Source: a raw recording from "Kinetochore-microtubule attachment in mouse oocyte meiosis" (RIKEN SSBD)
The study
The authors ask how the stability of attachments between kinetochores and spindle microtubules is regulated in time and space during meiosis I in mouse oocytes, including the part played by Aurora B and C kinases.

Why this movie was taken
It is one of a set of recordings made to follow Aurora B/C activity on chromosomes with a FRET sensor fused to histone H2B. The archive says 500 nM AZD1152, an Aurora B/C inhibitor, was added 1.5 h after nuclear envelope breakdown. The frame of addition is not recorded, and this oocyte may be an untreated control. Left: confocal fluorescence, maximum projection of 5 planes 5 µm apart; green is the donor channel, magenta the acceptor, scaled separately, so hue is not a calibrated ratio. Right: transmitted light, middle plane. 47 frames, about 5.03 min apart, 0 to 231.3 min; the stage at time 0 is not recorded. Field 30 µm, 0.119 µm per pixel. Bleaching is uncorrected; whole-field jumps are probably microscope re-centring.

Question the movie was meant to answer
Does the sensor signal on the chromosomes change during meiosis or after the inhibitor, and if so, when?

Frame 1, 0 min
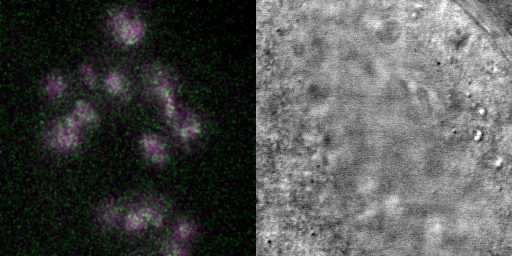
This is a mouse oocyte in or near meiosis I, where 20 bivalents, each a pair of homologous chromosomes held together by crossovers and cohesin, must be biorientated on a spindle built without centrosomes. Kinetochores capture microtubules. Aurora B and C phosphorylate kinetochore proteins and weaken attachments, so errors can be released, while opposing phosphatases allow correct ones to stabilise. The H2B-anchored sensor reads the balance of kinase and phosphatase activity along chromatin, rather than attachment itself. In the widely used Aurora sensor design, phosphorylation lowers FRET, so AZD1152, if added here, should raise acceptor relative to donor.

At this moment the chromosomes are condensed but not congressed. The H2B signal forms about ten separate clumps, some elongated, scattered over more than 20 µm around a chromatin-poor centre. That is fewer than 20, so several bivalents probably overlap in projection or lie outside the field or sampled planes. Around them, the cytoplasm is smooth and granule-poor, with no distinct nuclear envelope or nucleolus, which suggests early prometaphase soon after envelope breakdown, though the middle plane alone cannot exclude late prophase. Microtubules are unlabelled, so attachments cannot be judged. Donor and acceptor both mark every clump, giving a starting point but no calibrated kinase activity.

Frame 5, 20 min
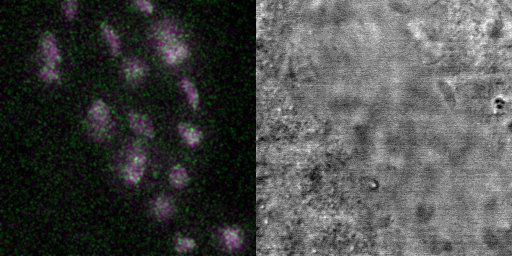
The chromosomes are individualising and repositioning, but have not congressed. Several broad H2B clumps resolve into smaller ovals and rods, giving about 14 separate bodies at 20 min, closer to the expected 20 bivalents, with some apparently outside the field. Continued condensation probably contributes, although movement through the widely spaced planes can also separate overlapping chromosomes or sharpen them.

The chromatin-poor centre partly fills as chromosomes on its two sides draw closer, mostly between 5 and 10 min. That change in spacing cannot come from stage drift; microtubule motors pulling or pushing chromosomes are a likely cause. Several rods now tilt in roughly the same direction, perhaps reflecting early forces along a common axis, but without labelled microtubules or kinetochores this does not establish biorientation. One rod is also visible in transmitted light, lying free in smooth cytoplasm with no nuclear boundary, which strengthens the prometaphase reading.

Donor and acceptor remain mixed on every chromosome, so no shift in Aurora B/C activity is evident.

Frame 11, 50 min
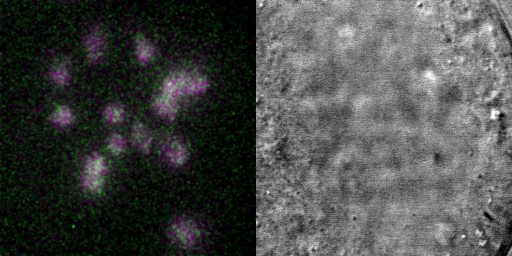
The bivalents are still in prometaphase: they rearrange strongly but do not align on a plate. The elongated array seen at 20 min becomes a rounder group about 18 µm across, with one H2B body remaining well apart from it. Several neighbours crowd into a patch on one side of the group between 25 and 40 min, loosen at 45 min and overlap again at 50 min, while bodies on the other side stay dispersed. Such reversible movements fit motor-driven transport and attachments that are not yet settled, though overlap in projection could imitate some of the crowding.

The shared tilt at 20 min did not persist, so my suggestion of forces along a common axis is weakened. Most bodies now look oval or round, probably from rotation and further compaction. In other mouse oocytes, chromosomes spread over a growing microtubule ball before biorientation; that may be happening here.

Donor and acceptor still mark every body without a consistent shift, giving no evidence of Aurora B/C inhibition.

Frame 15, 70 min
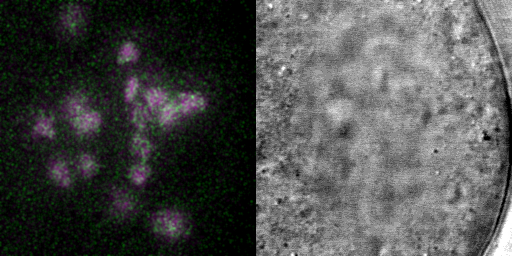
The bivalents are still in prometaphase, but they now spread far enough apart for most to be told apart. About 17 H2B bodies can be counted at 60 and 65 min, which brings the tally near the expected 20 and supports my view that earlier clumps were overlapping bivalents. From 55 min they gather on two sides of a thinly occupied gap, so the rounder group seen at 50 min did not last. By 70 min several bodies form a loose row about 17 µm long, bordering a dense cluster on the side facing the oocyte surface, while four or five lie across the gap and outliers remain.

The row could be an early belt around a developing spindle, as described in other mouse oocytes, or a chance alignment in projection. The cluster keeps reshaping, which suggests unsettled microtubule forces.

Donor and acceptor show no sustained shift, so Aurora B/C inhibition is still not evident.

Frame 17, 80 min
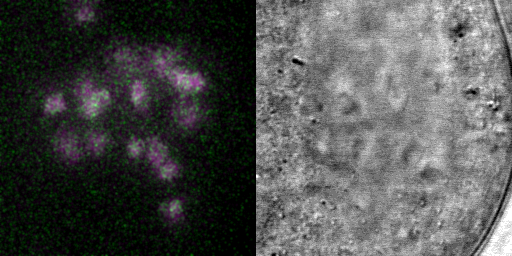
The bivalents remain in prometaphase, and the row seen at 70 min has not held. Most of the rearrangement comes by 75 min, when a gap opens midway along the row, its inner part overlaps a rod nearer the dense cluster, and its far end joins a neighbour in a compact group. By 80 min that group loosens into about three bodies. I therefore now favour a brief or chance alignment over an early stable belt.

The main H2B bodies now outline a thinly occupied centre about 19 µm across, with one bivalent inside and two outliers apart. This would fit chromosomes spread over a microtubule ball, but projecting five widely spaced planes could produce a similar outline. Several bivalents also appear in transmitted light within smooth cytoplasm, where granules are probably excluded by the forming spindle.

Separations between neighbours still change within minutes, as expected of unsettled attachments. Donor and acceptor remain mixed on every body, giving no visible sign of Aurora B/C inhibition.

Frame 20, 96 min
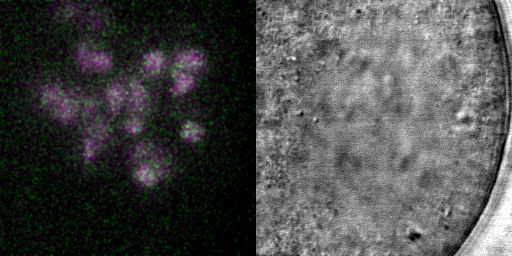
The bivalents remain in prometaphase, still moving without forming a plate, and the thinly occupied centre seen at 80 min has filled. By 85 min, several H2B bodies form an oblique chain through it, about 11-13 µm long. The chain is still recognisable at 91 min but broken by 96 min, when two bivalents lie side by side in the interior with a smaller body just beyond them. The open outline was therefore not a lasting arrangement, which weakens it as evidence for chromosomes covering a microtubule ball, although axial movement or rotation of the group could also change the projection.

One outlying bivalent stays 4-5 µm from its nearest neighbour until 91 min, then overlaps a blurred body by 96 min. Microtubule-based transport could be drawing it inward, but overlap in depth remains possible.

If recording began near envelope breakdown, AZD1152 would be due around now. Donor and acceptor look mixed by eye, but acceptor relative to donor on chromatin averages about 4% above its level in the first 40 min. That is the direction expected of Aurora B/C inhibition, yet the drift is small, was under way before 85 min and shows no step, so it cannot be attributed to the drug.

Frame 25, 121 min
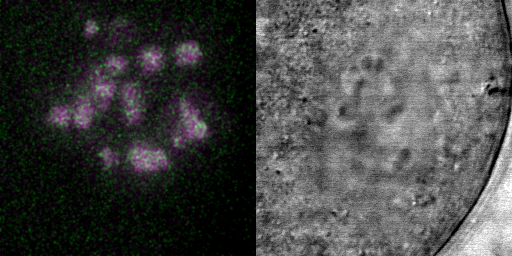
The bivalents are still in prometaphase, and over these 25 minutes they redistribute from a filled group to an open outline again. At 101 and 106 min an oblique chain of H2B bodies still crosses the interior. By 111 min several bodies crowd along one flank, and by 121 min they form part of a curved row about 17 µm long. Other bivalents gather into two compact groups on the opposite sides, leaving one rod inside. Continued motor-driven sliding along microtubules probably drives this.

In transmitted light at 121 min, bivalents in part of the row and the interior rod are visible together. They therefore probably lie near one depth, so this stretch of the row is less likely to be a projection artefact. The returning open centre modestly revives the microtubule-ball idea, but earlier rows dissolved within minutes, and no plate or shared bivalent axis is evident.

Acceptor relative to donor on chromatin now averages about 5% above its level in the first 40 min. Less sensor phosphorylation would give this direction, as inhibition of Aurora B/C should, but it built up gradually from before 60 min without a step near 90 min. Unequal bleaching, a change in depth or the display scaling could also produce so small a change.

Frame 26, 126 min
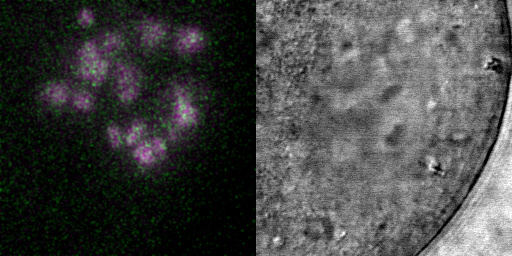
The bivalents remain in prometaphase, with neighbours separating and closing up within five minutes while the open centre persists around the interior rod. After discounting a common shift of the whole group, the clearest change is in the compact group facing the rod. Its broad H2B mass resolves into at least three lobes, one now nearer a small neighbour, which was about 5 µm from the mass and is now 2-3 µm from this lobe. Unsettled microtubule forces probably move them, though separation in depth could have unmasked overlap.

The curved row also loosens: a gap within it widens from about 3.5 to 5 µm as bodies on one side merge in projection. In transmitted light, the row has largely left focus while the interior rod remains visible. This suggests that the group rotated or the row moved in depth, so its shared depth at 121 min did not reflect a lasting belt.

Donor and acceptor show no consistent shift, so Aurora B/C inhibition remains unproven.

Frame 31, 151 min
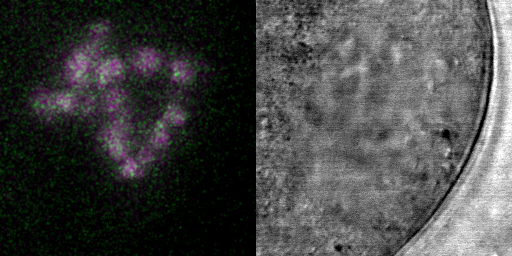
The bivalents are still in prometaphase, but most now sit along the edge of a chromatin-poor centre in an outline that lasts longer than earlier rows. At 131-136 min the interior bivalent joins an oblique chain from the large cluster. This chain and the flank facing the oocyte surface converge into a V, clear from 141 min. By 151 min, with the bodies across its open end, they make a nearly closed loop about 9 by 13 µm.

The V's persistence over several frames modestly favours chromosomes sliding outward around a growing spindle. Other mouse oocytes form such a prometaphase belt [PMC12457643], so this may be one viewed obliquely, though microtubules are unseen and projection could still create the loop. The large cluster and a side group remain outside it. An outlier in that side group, isolated at 136 min, later abuts a neighbour, so attachments probably remain unsettled.

Acceptor relative to donor makes no further gain and averages about 3% above its level in the first 40 min, too little to show or exclude Aurora B/C inhibition.

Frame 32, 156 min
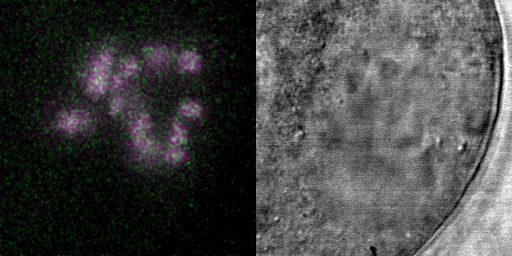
The bivalents are still in prometaphase, and the loop around the chromatin-poor centre survives but changes shape. After discounting a general shift of the oocyte, the tip of the V has blunted into a U. The body that marked the tip is no longer distinct there, and an oval body now ends the flank facing the oocyte surface. The opposite arm, nearly continuous at 151 min, has broken, leaving a small body about 3 µm from its nearest neighbour along the arm. An open centre that outlasts such local changes fits chromosomes sliding around a growing spindle, though rotation of the whole group would also alter the outline.

Outside the loop, the side group closes from two bodies about 2.5 µm apart into one broad mass, and the faint signal linking it to the arm disappears. The small outlier beside the large cluster probably joins it. These changes suggest unsettled attachments, or overlap in depth; no plate is forming.

Acceptor relative to donor does not change in these five minutes, so nothing new points to Aurora B/C inhibition.

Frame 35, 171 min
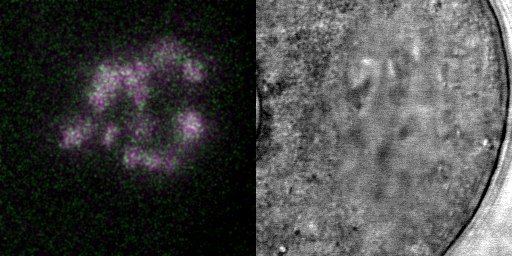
The bivalents are still in prometaphase, and the open centre persists while the chromatin around it rearranges. The arm opposite the oocyte surface is thick at 161 min, thins by 166 min and leaves only a dim body inside by 171 min. Over the same frames, the base of the U becomes a short row, and three separate bodies on the surface-facing flank blur together, then give way to one compact body. The outline is now rounder and gapped, about 10 by 13 µm. Bivalents sliding around a growing spindle would explain this, but rotation or depth changes could also dim the arm and reshape the outline.

The large cluster merges with its neighbour, while the side group resolves into two bodies at 166 min and partly blends again, so local positions remain unsettled. No plate is forming.

Acceptor relative to donor stays near the level of the previous 20 minutes, a few percent above the start, giving no further sign of Aurora B/C inhibition.

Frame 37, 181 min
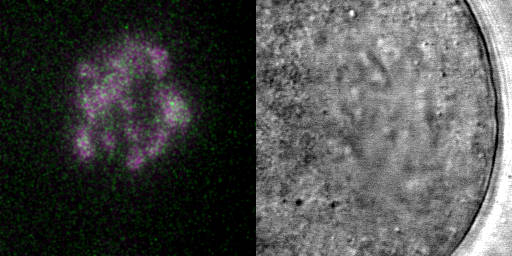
The bivalents are still in prometaphase, but now the group turns and tightens as a unit, with local exchanges on top. Relative to one another, the side group, large cluster, surface-facing flank and basal row all swing in the same sense, by roughly 15-20° and the row by more, so by 181 min the row runs obliquely into the flank. The distance from side group to flank shrinks from about 14 to 11-12 µm. Forces from a growing spindle could turn and draw in the chromosomes together, but rolling of the whole oocyte could do the same.

The chromatin-poor centre narrows but survives. The arm that had dimmed by 171 min is a thin chain again at 176 min, so its dimming probably reflected depth rather than lasting dispersal. The large cluster blurs into an oblique band with a small body beside it. No plate is evident.

Acceptor relative to donor remains a few percent above the start with no further gain, so Aurora B/C inhibition is neither shown nor excluded.

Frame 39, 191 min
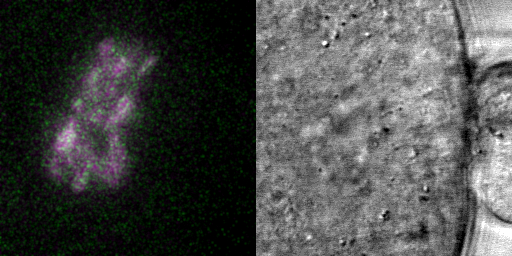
The oocyte has probably begun to leave meiosis I, although its bivalents never settled on a plate. Over ten minutes the rounded H2B bodies draw out into thin rods and strands. A two-chambered block at 186 min becomes an oblique array about 19 by 10 µm, with one small opening and an outlying rod. Homologues pulled toward opposite poles while some remain wrongly attached would look like this; a belt turned edge-on is the main alternative, since two chromosome sets have not separated.

The oocyte surface changes too. Its border is smooth and convex at 186 min, but by 191 min it has flattened and a rounded, granule-containing body about 19 µm across lies against it. In other mouse oocytes the cortex protrudes as anaphase proceeds, because loss of Cdk1 activity drives the spindle outward [PMC6168559]. A budding polar body is therefore likelier than an unrelated cell, though its formation fell between frames and its visible part has no H2B signal. Granules also spread into the formerly smooth zone around the chromosomes, perhaps because the spindle that kept them out is breaking down; a change of viewpoint could contribute.

Acceptor relative to donor slips by a few percent, opposite to the change expected from Aurora B/C inhibition.

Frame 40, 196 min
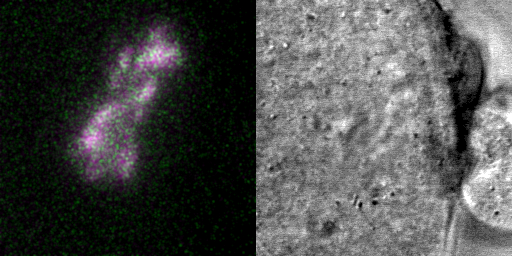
The chromosomes are being stretched along one axis, as in an anaphase in which the sets cannot come apart cleanly. The H2B array is now about 20-21 µm long and 6-8 µm wide, narrower than at 191 min, and its small opening has closed. A bright mass occupies the end nearest the oocyte surface, thin oblique strands cross a waist midway, and the far end is a broad group with two arms. Strands bridging two masses would fit homologues or chromatids held by wrong attachments, but kinetochores are unlabelled and turning of a chromosome belt edge-on could account for some of the narrowing.

The cortex beside the array is also remodelling. A dark bulge appears on the border next to the rounded body, which now looks lobed and still has no H2B signal, so the outpocketing that normally makes a polar body may be under way without taking chromosomes with it. The near end of the array lies only about 2 µm from the border in projection, and granules now fill the cytoplasm around it, which is consistent with a shrinking spindle.

Acceptor relative to donor stays slightly below its mid-recording level, giving no sign of further Aurora B/C inhibition.

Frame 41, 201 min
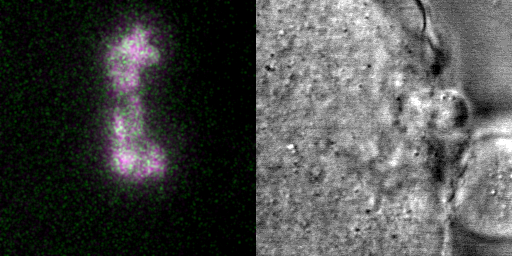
The stretched chromosomes remain bridged rather than separating, so this resembles a failing anaphase more than a metaphase plate. The H2B array is about 18-20 µm long, its midsection has thinned to roughly 3-4 µm, and its broader ends, whose centres lie about 13 µm apart, hook toward the oocyte surface. Signal on the chromatin brightens as its projected area shrinks, so the chromosomes are also packing together. The array turned about 30° in five minutes, so a change of viewpoint may still exaggerate the thinning.

The surface next to the array is irregular: a small bulge about 4-5 µm wide stands at the border beside the larger rounded body. Neither contains H2B signal. This fits active contraction and outpocketing of the cortex, but no chromosomes have entered a polar body. The array lies alongside the border instead of pointing at it, an arrangement that would not place one set in a bud.

Acceptor relative to donor is about 5-7% below its level at 100-130 min. That is opposite to the effect of Aurora B/C inhibition, although denser chromatin may also alter the measured ratio.

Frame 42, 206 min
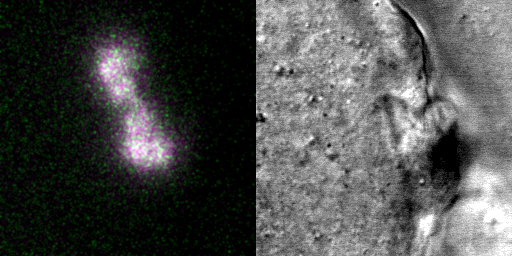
The chromosomes now recoil and pack together instead of completing separation. The H2B array shortens from about 20 to 17-18 µm, loses the hook at one end, and its two masses move from about 13 to 10 µm apart while a narrow bridge of signal still joins them. Loss of the stretching force as a spindle collapses could let bridged chromosomes draw back together. Congression onto a plate would also bring them closer, but it would not explain the simultaneous brightening into masses in which single bivalents can no longer be told apart. The array tilts by another 20°, so foreshortening may contribute.

The oocyte border folds into a deep cleft where the small bulge was, and the larger rounded body beside it has lost its clear outline. A cleavage furrow ingressing and then slackening would look like this. H2B signal still lies within the oocyte, so no polar body carrying chromosomes has formed.

Acceptor relative to donor remains below its mid-recording level, so nothing here suggests a new rise from Aurora B/C inhibition.

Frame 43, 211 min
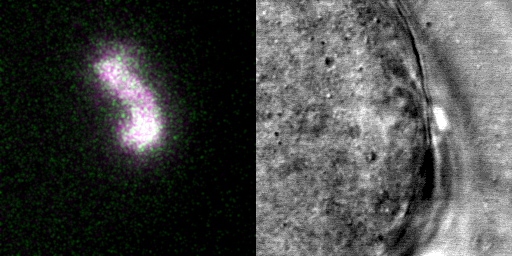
The oocyte appears to have abandoned a polar body: its border is smooth again, and the cleft and rounded body are no longer visible. Retraction after an incomplete division is the likeliest reading. Other mouse oocytes with Aurora B and C both impaired begin to extrude polar bodies and then retract them, as also reported with AZD1152 [PMC3937256], so this behaviour fits inhibition, although this oocyte's treatment is undocumented. Rolling of the bud out of view cannot be fully excluded.

The chromosomes fuse into a single compact mass. The bridge seen at 206 min fills in, leaving a curved H2B band about 4 µm wide in its bright core and 11-14 µm long, brightest at one end. Projected chromatin area is now less than half that at 181 min, and mean signal about three times higher, so much of the brightening comes from packing and overlap. The centre of the mass lies about 5 µm from the border, compared with 13-14 µm at 186 min, and granular cytoplasm surrounds it. Together these suggest that the spindle has collapsed near the cortex, though microtubules are unseen.

Acceptor relative to donor is at its lowest, but some pixels are now clipped, so this frame's ratio is unreliable.

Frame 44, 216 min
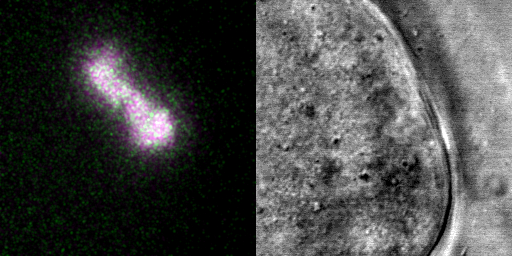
The chromatin holds as one fused bar close to the oocyte surface, with no sign that separation resumes. The H2B band's curl opens, so it is nearly straight, about 13-15 µm end to end and 3-4 µm wide in its bright core, with a slight midway narrowing that stays filled. The straight outline could suggest a metaphase plate, but single bivalents cannot be distinguished and granules fill the cytoplasm beside it where a spindle would exclude them. A collapsed chromosome mass after a failed division therefore fits better.

The border stays smooth, with no cleft or bud, so the surface has not started another extrusion. The band turns about 20° and lies about 5 µm from the border. This slow turning could be drift of the mass or rolling of the oocyte.

Acceptor relative to donor stays about 7-8% below its mid-recording level. Sensor rephosphorylation would give that direction, but the dense chromatin and display scaling prevent a firm reading, and the earlier small rise cannot be separated from bleaching.

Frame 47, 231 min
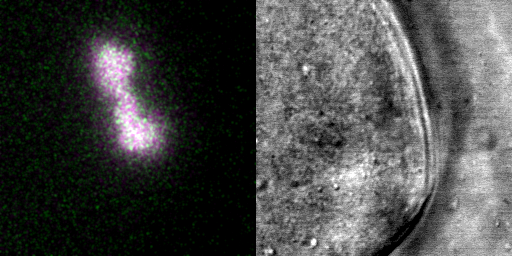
The chromatin stays in one compact mass to the end of the recording, so the failed division is not reversed or repeated. The two H2B end masses remain about 9 µm apart, the array keeps roughly the same length, about 13-16 µm depending on where its edge is drawn, and the filled waist between them, near 3 µm, never clears. This dumbbell shape probably preserves the two partly separated groups and the bridge between them. A hollow prometaphase belt viewed edge-on could have a similar outline, but the earlier stretching, the cleft and the loss of the smooth zone around the chromosomes argue against it.

The oocyte border remains smooth and free of any polar body, and the mass stays near the cortex. It turns by about 25° after 221 min, through slow drift, rotation or rolling.

Acceptor relative to donor holds steady, about 8% below its level at 100-130 min, with no new gain. Aurora B/C inhibition is better suggested by the aborted division than by this ratio; corrected intensities, depth information and the treatment record are needed to test it.

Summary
In a mouse oocyte entering meiosis I, 20 bivalents must attach to microtubules and biorient. Aurora B/C weaken attachments by phosphorylating kinetochore proteins, phosphatases oppose them, and the H2B sensor reports that balance on chromatin. At 0 min, condensed chromosomes lay scattered in granule-poor cytoplasm, probably soon after envelope breakdown. By 60-65 min about 17 bodies could be told apart. They kept rearranging, and rows formed and dissolved between 70 and 126 min, as expected of unsettled attachments. From about 141 to 181 min, many bivalents outlined a chromatin-poor centre, possibly a prometaphase belt around an unseen spindle. No plate formed. From 186 to 201 min the chromosomes drew out into bridged strands about 20 µm long. A rounded body, bulges and then a cleft appeared at the oocyte surface from 191 to 206 min. By 211 min these were gone and the chromosomes had fused into one compact, bright mass near the cortex, where they stayed. The likeliest reading is an early, abnormal anaphase and a polar body that was begun and retracted. Undisturbed mouse oocytes enter anaphase 7-9 h after envelope breakdown [PMC6168559].

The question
The sensor answers only weakly. Acceptor relative to donor on chromatin rose by about 5% between roughly 45 and 120 min, without a step, stayed slightly raised to 181 min, then fell by about 8% below its peak as the chromatin compacted. In the widely used design lower FRET means more phosphorylation [PMC4798973], so the rise has the direction expected of Aurora B/C inhibition and the fall the opposite. Two other oocytes of the set showed a similar rise and fall. A third showed a flat ratio and no exit from meiosis I. Treatment labels are missing, the channels are scaled separately and bleaching is uncorrected, so neither change can be assigned to kinase activity. The aborted division is stronger, though indirect, support for inhibition: mouse oocytes with both kinases impaired, including by AZD1152, start and then retract polar bodies [PMC3937256]. Background- and bleach-corrected ratios per chromosome, beside documented controls, are needed.

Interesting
1. The oocyte apparently tried to divide without an aligned plate. Aurora B/C inhibition could weaken the spindle checkpoint and then block cytokinesis. Confidence is fairly high for the surface change and chromosome compaction, moderate for a retracted polar body, low for the drug as cause. Labelled microtubules, a cyclin B reporter and known treatments would test it.

2. Chromatin area fell more than twofold and mean signal tripled from 181 to 211 min. Packing and overlap explain most of the brightening. Spindle collapse may have let stretched, bridged chromosomes recoil, since granules filled the formerly smooth zone around them. Confidence is high for compaction, moderate for loss of the smooth zone, low for its cause. Microtubule imaging through full depth would decide.

3. A chromatin-poor centre outlasted its changing neighbours from about 141 to 181 min. Bivalents may be held at the spindle surface before they biorient stably. Confidence is moderate for the open centre, low for a belt. Labelled kinetochores in closely spaced planes would test it.

